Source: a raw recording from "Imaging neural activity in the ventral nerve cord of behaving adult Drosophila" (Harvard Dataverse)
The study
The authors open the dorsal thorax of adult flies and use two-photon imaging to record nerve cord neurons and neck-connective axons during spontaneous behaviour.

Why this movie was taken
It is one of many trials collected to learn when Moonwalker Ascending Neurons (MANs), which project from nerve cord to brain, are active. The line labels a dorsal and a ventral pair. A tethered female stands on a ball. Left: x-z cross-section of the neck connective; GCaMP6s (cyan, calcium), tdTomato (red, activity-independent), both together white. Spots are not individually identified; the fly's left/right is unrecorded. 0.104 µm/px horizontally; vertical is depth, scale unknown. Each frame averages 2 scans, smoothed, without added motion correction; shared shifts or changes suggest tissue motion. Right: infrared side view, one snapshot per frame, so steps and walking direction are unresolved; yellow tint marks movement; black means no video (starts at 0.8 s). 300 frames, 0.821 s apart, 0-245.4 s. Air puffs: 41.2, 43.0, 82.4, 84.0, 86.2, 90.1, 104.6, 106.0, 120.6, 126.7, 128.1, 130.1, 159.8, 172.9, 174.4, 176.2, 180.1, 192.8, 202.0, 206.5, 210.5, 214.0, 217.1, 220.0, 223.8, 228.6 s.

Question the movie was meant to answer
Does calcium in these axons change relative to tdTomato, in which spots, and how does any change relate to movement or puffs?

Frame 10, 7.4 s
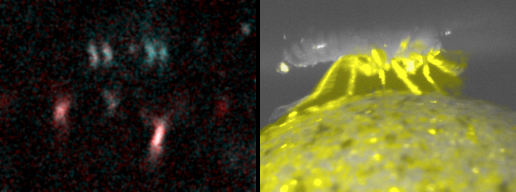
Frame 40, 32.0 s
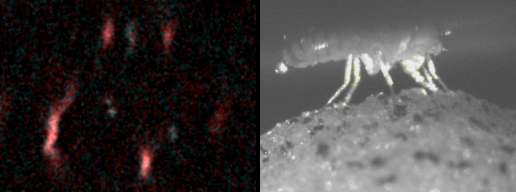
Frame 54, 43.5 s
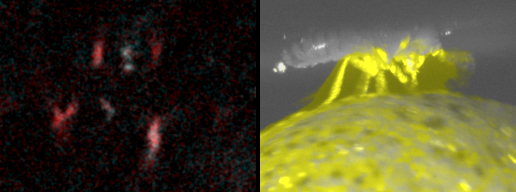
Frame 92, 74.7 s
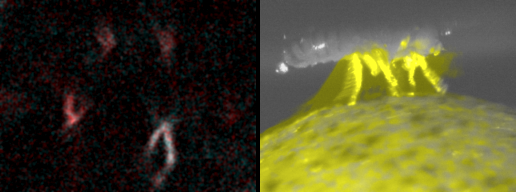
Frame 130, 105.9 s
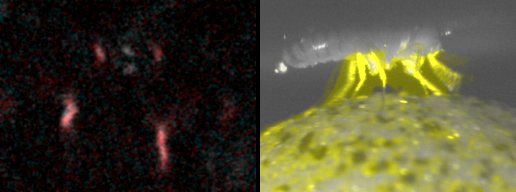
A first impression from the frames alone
A bilateral pair fires together in brief bursts that most walking does not recruit. Seen: both flanking axons gain GCaMP6s over tdTomato together in about six bursts (near 7, 95, 111, 137, 143 and 185 s) and decay within seconds. They stay tdTomato-rich during long vigorous movement at 48-79, 153-156, 160-171 and 202-215 s. Both sides change in the same frames, and deeper axons under the same tissue motion often keep their balance. Inference: the pair shares bilateral input about a particular motor event, such as backward stepping, pushing on the ball or a sudden effort, and not walking as such. Earlier work links MANs to pushing and backward walking, so the selectivity partly fits what is known. The unresolved part is which event separates the few recruiting bouts from the many others.

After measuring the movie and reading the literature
Moonwalker axon pair fires together, rarely during walking
In this fly two upper nerve fibres light up together in five short episodes and stay dim through about 82% of its movement, which fits the authors' published finding that this pair reports the fly pushing down on its ball, although a second fly's pair was active in nearly every bout.

The fly's two shallow flanking axons do what the first reader saw. Inside masks drawn only on the red label, the calcium-to-red ratio rises in both axons in five of five episodes, starting at 6.6, 92.8, 110.0, 135.5 and 183.9 s. Left and right correlate at 0.93, against at most 0.28 for shifted traces. The agreement is mainly in the bursts: outside them it falls to 0.31. Green rises 3.5- and 5.1-fold while red changes by 2-10%, nearby background hardly changes, and mask size makes little difference. Averaging two scans doubles the spots but would not brighten green alone, so motion or processing is a poor explanation.

In this fly most movement does not recruit the pair: eight of thirteen bouts contain no burst, and 82% of moving time stays near baseline. The deeper axons are only partly independent; the left one partly follows the dorsal pair (r = 0.42).

The synchrony repeats in three of three other movies, from two more flies (r = 0.92 each), though in one of them the spots lie close together and are not identified as dorsal. The silence during walking does not generalise. It holds in one further fly (3 of 11 bouts recruited) and fails in the other, where every bout is active, apart from 20 s of quiet fast walking.

Puffs give no immediate burst: none of 26 is followed by an onset within 2.5 s, although they start the ball moving. A delayed link is not excluded; four of five onsets come within 6 s of a puff (p = 0.08).

The cause is untested here. One snapshot per frame resolves neither force nor direction, and a crude measure of ball depression was null in this movie and one other, weakly positive in fly 4. Pictures around 136-143 s, with a stretched hind leg and lifted forelegs, suit a push or a struggle equally.

The source paper supplies the likely answer. It reports a left-right correlation of 0.96 for the dorsal pair in five flies and ties its events to pushing down with all six legs. A later study found MANs encoding pushing and backward walking more prominently than forward walking. So the observation is real but ordinary for these neurons; that pushing is the event is taken from print, not shown here. What is left is minor: the missing immediate puff response in one fly, and an unexplained difference among three.

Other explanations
1. Tissue motion, focus or processing. Red is flat, ratio is unrelated to position, background is flat, and mask size does not matter. Averaging two scans doubles spots and smoothing blurs time and edges, but neither raises green alone in two separated axons. About 2%. In fly1 doubled images bring the two spots close together, so its r may be inflated.
2. Direct puff response. For: four of five onsets fall 2.7-5.4 s after a puff. Against: 0 of 26 puffs has an onset within 2.5 s; dMAN change at 0.8-2.5 s is -0.002 (p = 0.48) while ball movement rises (p < 0.0005); four of five within 6 s has p = 0.08. A delayed effect at 2.5-6 s is not excluded (+0.108, p = 0.13). The first burst precedes all puffs. About 3%.
3. Walking or arousal in general. For: 5 of 5 onsets here lie in movement, and fly4 is high in nearly all bouts. Against: 82% of movement here is quiet; r with ball movement is 0.04-0.11 in all four movies. About 12%.
4. Backward walking, foreleg lifting or struggling. For: frames 167-175 show an extended hind leg, lifted forelegs and gathered legs. Cannot be separated from pushing here. About 20%, overlapping with the best explanation.

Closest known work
PMC6197219, opened, the nearest: same line, axons and bilateral synchrony, with the event named as six-leg push-down. Left over: the share of walking that leaves the pair silent, and the puff result, neither of which I found stated.
PMC10076225, opened at passages: MANs show prominent encoding of pushing and backward walking and weaker encoding of forward walking. That study used OpGCaMP6f and classified behaviour; it explains the selectivity seen here.
PMC7710706, not opened: targets of descending moonwalker neurons, not MAN activity.

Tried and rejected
Ball-edge height as push-down proxy: null in two movies, weak in two, no positive control; the right-hand edge was unusable because its quartiles spanned 46 px in the main movie. Puff-triggered averages of dorsal and deep axons: nothing significant, positive control (ball) responded. Bursts as readout of amount of movement: r = 0.04-0.11. Background, saturation and mask-size checks: bursts survive. Earlier comparison of flies used different thresholds; replaced by a common one. Fly1 ROIs 3 and 4 were not clear axons and are not used.

